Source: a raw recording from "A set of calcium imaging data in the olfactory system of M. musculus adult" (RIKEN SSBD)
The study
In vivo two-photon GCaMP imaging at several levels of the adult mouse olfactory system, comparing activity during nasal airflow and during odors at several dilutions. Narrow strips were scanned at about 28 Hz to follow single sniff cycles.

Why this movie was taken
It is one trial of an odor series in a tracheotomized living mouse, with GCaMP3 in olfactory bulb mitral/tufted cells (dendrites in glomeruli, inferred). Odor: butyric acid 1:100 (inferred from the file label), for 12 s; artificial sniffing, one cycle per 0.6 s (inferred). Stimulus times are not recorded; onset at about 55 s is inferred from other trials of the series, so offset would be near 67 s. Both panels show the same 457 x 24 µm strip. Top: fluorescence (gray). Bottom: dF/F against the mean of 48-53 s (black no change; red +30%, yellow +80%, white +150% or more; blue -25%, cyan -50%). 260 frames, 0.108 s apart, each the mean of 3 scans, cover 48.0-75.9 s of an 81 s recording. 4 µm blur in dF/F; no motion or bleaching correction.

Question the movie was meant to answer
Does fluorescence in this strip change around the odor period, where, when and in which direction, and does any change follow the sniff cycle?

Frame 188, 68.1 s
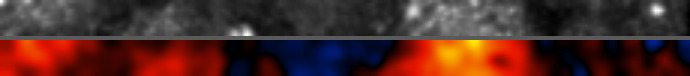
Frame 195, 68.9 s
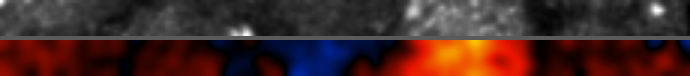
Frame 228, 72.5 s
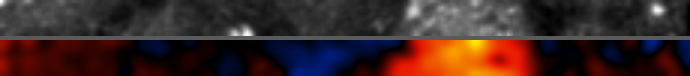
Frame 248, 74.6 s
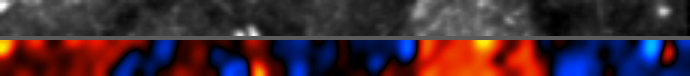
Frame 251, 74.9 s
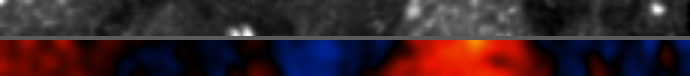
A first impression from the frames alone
One glomerulus responds more strongly after the inferred odor offset than late in the odor, and keeps firing at every sniff for about 8 s. Seen: first-tuft sniff peaks sink to about +25% late in the odor. At 68.1 s they jump within about two frames to +60 to 75%. They stay near +70% to about 71 s and are still about +46% at 75.9 s, with troughs also raised to +20 to 30%. The other excited regions lose their odor drive over the same period. Before the odor, the same airflow moved this tuft only about 4% either side of its mean. Earlier notes report the same increase in all four trials. Established: off responses exist in mitral/tufted cells, and strong odor can adapt or spike-block sensory axons. Inference: this is a graded, sniff-gated return of drive rather than one rebound burst. A high-affinity glomerulus saturated at 1:100 that recovers as concentration falls would fit. So would release from inhibition by neighbouring glomeruli, or an increase in excitability that lets plain airflow drive it strongly.

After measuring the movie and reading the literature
Smell-driven patch brightens after strong odor ends
One patch of a mouse's smell centre was only weakly active for most of a strong odor, then, at about the time the odor should have ended, began to flash two to three times more strongly with every sniff and was still flashing, though fading, about eight seconds later; this happened in all four recordings of that one place.

What cannot be tested comes first: no dilution series, blank trial, odor trace or sensory-axon recording is available, odor offset is inferred, and all evidence is one patch in one field. The cause is therefore open.

In a tracheotomized mouse, with air drawn through the nose every 0.6 s, a strip of olfactory bulb was filmed during inferred butyric acid 1:100. One glomerulus-like patch (the 'tuft') behaves unlike the other four regions measured. Before odor each sniff moves its calcium by only 3-4%. When odor arrives it responds first, in 4 of 4 trials and by three criteria, though by only about one frame. It peaks at +56% and within about 3 s settles to pulses of +20%. Near the inferred odor end it rises from +6 to +47% in two frames, builds to about +62% and is still near +40% at the end. Post-odor peaks are 2.7- to 3.5-fold the late-odor peaks in 4 of 4 trials.

Could processing have produced it? Averaging three scans limits timing to 0.108 s, and the 4 µm blur explains the rise of the adjacent bright spot, but neither makes a step in raw gray. A single plane cannot exclude axial movement, but neighbours change the other way. Trial 19 drifts 2-3 px and one landmark dims by a third, yet simulated shifts change the tuft by 6% or less. The excerpt ends at 75.9 s, so the full duration is unseen.

The best account is a sensitive glomerulus driven past its optimum, then recovering as leftover odor thins. Its off pulses keep the sniff phase of the odor pulses and sit a quarter cycle from the pre-odor airflow phase, in 4 of 4, which argues against plain airflow driving a more excitable glomerulus. Three points weaken the account. The middle region also goes silent after a transient but responds last by two criteria and does not recover. Similar onset and off peak order follows a session-wide decline. On-off map agreement is only a little above late-off agreement in two trials. Inhibition is a live rival: the right region falls too early and L1 too late in two trials to be the trigger, but L2 falls near the tuft's rise.

The nearest opened paper, PMC11908152, shows that sensitive mitral/tufted glomeruli often respond less at high concentration; PMC13066794 shows long off activity in mouse glomeruli. What remains new is the two together within one trial, sniff by sniff, in one glomerulus. The source paper was not found and Lecoq 2009 was not available. I score it a repeatable new case of a known kind.

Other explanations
1. Release from inhibition by neighbouring glomeruli, with residual odor as drive. About 30% as main cause, overlapping with the best explanation. For: PMC11908152's model needs inter-glomerular inhibition for the fall at high concentration; the half-change of L2 (68.03-68.36 s range with L1 in two trials) is near that of the tuft (68.25-68.57 s). Against: the right region half-falls at 67.71-67.92 s, 0.3-0.75 s before the tuft rises, so release by it alone is unlikely; L1 half-falls after the tuft in 2 of 4 trials (69.11 s), so L1 cannot be the trigger there. L2 and regions outside the strip remain candidates.

2. Rise in excitability or rebound, driven by plain airflow. About 8%. For: off responses can last seconds. Against: airflow gave only +/-3-4% before, and off pulses sit about 0.25 cycle away from the pre-odor airflow phase in 4 of 4. Caveat: the weak pre-odor signal may be partly neuropil, and a changed cell state could shift phase, so not excluded.

3. Contamination or pressure pulse at valve switching. About 8%. Against: the right region's airflow modulation after odor (3.2-4.6) is no larger than before (4.6-5.6). A blank trial is needed.

4. Movement, focus, saturation or display. Under 2%. Against: neighbours go the other way, shifts of 5-12 px give 6% or less, both panels agree. Note: within the post period the tuft correlates weakly (r 0.17-0.36) with horizontal shift, and axial movement has no independent label.

5. Normalisation or bleaching. Under 1%.

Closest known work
Nearest opened: PMC11908152 (passages). Mitral/tufted glomeruli in awake mice; nearly half increase then decrease with concentration, more so when sensitive, modelled by ORN saturation plus inhibition. Same: weak output at high concentration. Differs: across dilutions, not within one trial; the passages read do not describe recovery after odor; it says its drop is not rapid adaptation, whereas here strong first sniffs precede the fall. Left as new: the jump at about odor offset in one trial, resolved sniff by sniff, in one glomerulus.

PMC13066794 (opened, passages): mouse M/T glomeruli and locust neurons; off responses anticorrelated with on responses, odor information lasting up to a minute, rebound excitation after suppression. Differs: this tuft is excited during the odor, and its off activity is sniff-locked.

PMC3578271 (opened, passages): transient off responses in mouse juxtaglomerular neurons; other cell class.

PMC8059884 (opened, passages): glutamate drive to M/T dendrites, onset-transient and prolonged post-odor patterns; no jump at offset in the passages read.

PMC7335155 (opened): sensory inputs saturate at different levels; no off response in the matches.

PMC5890244 (opened): M72 M/T cells, first sniff only. PMC6175855 (opened): glomerular neuropil follows the light stimulus. PMC8474650 (opened): no match for offset terms.

Not available: PMC6666444, Lecoq 2009, 'Peripheral adaptation codes for high odor concentration in glomeruli' (title from a reference list), which could already hold the essential result; PMC2724327, Fletcher 2009.

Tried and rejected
Tested and failed to explain the jump: movement, saturation, repeated frames, colour-scale artefact, general airflow increase. Landmark motion of 'about 1 px or less' was my earlier reading; registration shows trial 19 moves 2-3 px on average, so it is withdrawn for that trial. Trial-order agreement of onset and off peaks was withdrawn as evidence (session-wide decline). Map correlation was downgraded, since late-off maps also correlate. A phase difference between weak and strong odor states was sought and not found, but a difference from the airflow phase was. A second glomerulus with the same behaviour was sought: none of the other four regions shows it (0 of 4).

